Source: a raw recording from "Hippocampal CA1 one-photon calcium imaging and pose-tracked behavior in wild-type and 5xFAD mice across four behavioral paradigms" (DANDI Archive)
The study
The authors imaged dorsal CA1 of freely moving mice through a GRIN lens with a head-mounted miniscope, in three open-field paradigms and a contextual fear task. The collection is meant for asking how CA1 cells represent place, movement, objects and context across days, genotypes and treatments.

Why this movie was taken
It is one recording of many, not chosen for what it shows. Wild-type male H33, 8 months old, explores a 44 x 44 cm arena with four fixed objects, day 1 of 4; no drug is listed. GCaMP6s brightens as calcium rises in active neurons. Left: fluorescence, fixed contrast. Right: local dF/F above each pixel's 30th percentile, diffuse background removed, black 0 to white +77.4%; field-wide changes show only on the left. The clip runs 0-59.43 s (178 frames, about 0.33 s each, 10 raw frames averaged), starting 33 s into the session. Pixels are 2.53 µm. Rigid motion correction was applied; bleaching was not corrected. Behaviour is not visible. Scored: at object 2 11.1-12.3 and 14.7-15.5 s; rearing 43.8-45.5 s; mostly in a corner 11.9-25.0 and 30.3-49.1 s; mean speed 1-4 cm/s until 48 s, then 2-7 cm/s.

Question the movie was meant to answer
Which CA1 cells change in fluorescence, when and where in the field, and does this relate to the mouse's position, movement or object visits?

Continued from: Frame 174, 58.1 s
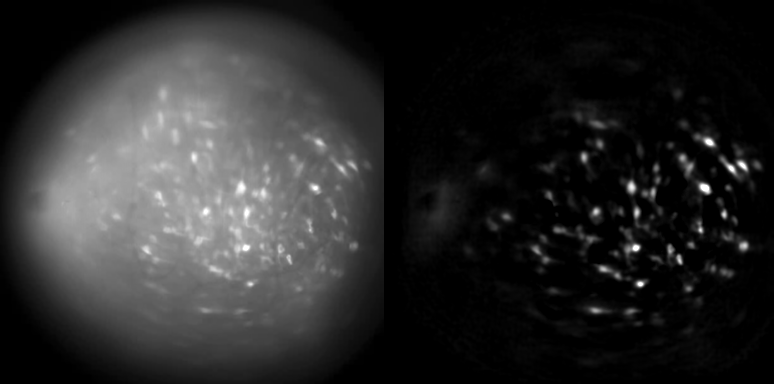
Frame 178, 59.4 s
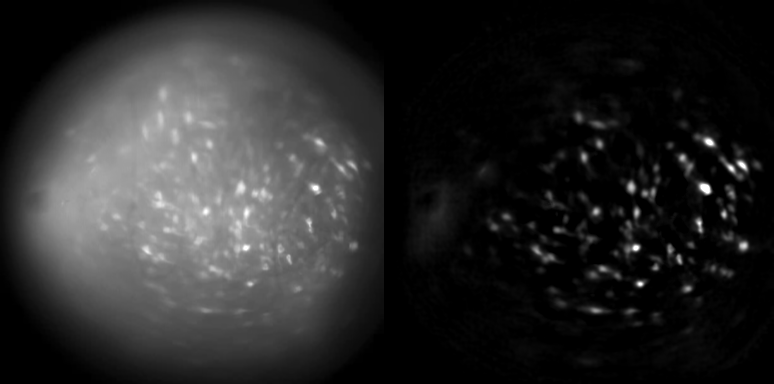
The CA1 population ends the clip still trading activity between individual cells, many of them bright at once, while the mouse moves slowly in a corner. An upper-central soma climbs from faint at 58.1 s to clearly bright by 59.4 s. On the glow-facing side, a streak-like body appears beneath an active soma by 58.8 s and persists, perhaps an adjoining cell or process. Toward the cluster, the soma that rose near 57 s remains among the brightest, through continued spiking or slow decay, and a narrow, two-lobed cell below it brightens by 58.8 s. Meanwhile, the large central soma, the lower-central one and several elongated cells near the lower margin dim, fitting calcium clearance after their bursts. Diffuse fluorescence keeps easing down.

Dark lines near the cluster stay sharp, so a small focus shift may contribute to the weaker changes, including the streak. No object visit is scored. Across this minute, bursts before, during and after scored behaviours show shifting ensembles, with new bursts at much the same rate whatever the mouse was doing, so single episodes cannot establish place, movement or object tuning. The diffuse signal is different: it rose when the mouse moved and fell when it was still.

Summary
Dorsal CA1 neurons integrate CA3 and entorhinal input, while local interneurons limit how many fire together. Bursts admit calcium, which GCaMP6s reports with a fast rise and slow fade; here strong transients took a median of about 6 s to halve, so a bright cell may have stopped firing seconds ago. Over this minute, activity passed among small sets of scattered cells. Many were already bright at 0 s. A neighbouring pair near the dense cluster rose by 2.4 s and then followed separate courses. Glow-facing cells joined by 7.4 s, cluster and central cells by 16.8-19.5 s, and a knot of glow-facing somata held from 33.9 to 37.6 s. Strongly active cells were few at 38.9 s and most numerous near 58.4 s. New bursts started at about 5 per second throughout among some 200 resolved spots, with no second more synchronous than chance. Diffuse fluorescence had its own course, rising at 3-8 s, 25-28 s and, by about a fifth, at 50-56 s. Small focus shifts near the cluster probably contribute to the weaker changes, especially after 53 s.

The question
The movie partly answers this. Scattered somata change, and the brightest sets differ at 0.0, 12.1, 27.2, 52.7 and 59.4 s. Their bursts show no clear relation to behaviour: onset rates were similar at object 2, in corners, during rearing and during running. Some bursts began about a second before the first object visit, and few started during the second. Active sets turned over within each long corner stay. One cell flared before the rear and several strong ones within a second of its start, but one rear proves nothing. The diffuse signal did relate to movement: it rose in each faster stretch and correlated with speed (rank correlation 0.64, and 0.80 with speed 2 s earlier). The same sign appeared in four other recordings, one of this mouse and three of other mice (0.36-0.78). Place tuning needs many passes and the tracked path.

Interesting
First, why does the diffuse signal follow speed when burst onsets do not? Movement-related input to neuropil is my favoured explanation. The CAG promoter is not neuron-specific, and astrocytes respond to locomotion in cortex (PMC10278990), so glia could contribute, as could blood flow or tissue movement. I am fairly confident of the correlation and unsure of its cause. Neuron-only expression with a calcium-insensitive reference fluorophore would test it.

Second, some adjacent cells diverged (the bright pair after 10 s, central neighbours at 49.7 s). Across all pairs, cells 15-75 µm apart rose together no more than distant ones, matching the lack of topography in two-photon work (PMC12933062). The apparent local groups (16.8-19.5 s, 32.6-33.9 s) therefore need no special local wiring. I am fairly confident, though optical overlap limits the closest pairs; two-photon imaging would help.

Third, fluorescence across the whole field fell 6% in a third of a second at 12.1 s, with smaller quick falls at 28.2 and 57.1 s. These are faster than somatic decay, so head movement or light collection may be involved. The marginal glow faded over the first half-minute and was back to its starting strength by 56.4 s, which excludes simple bleaching. Recording head acceleration would separate movement from activity.

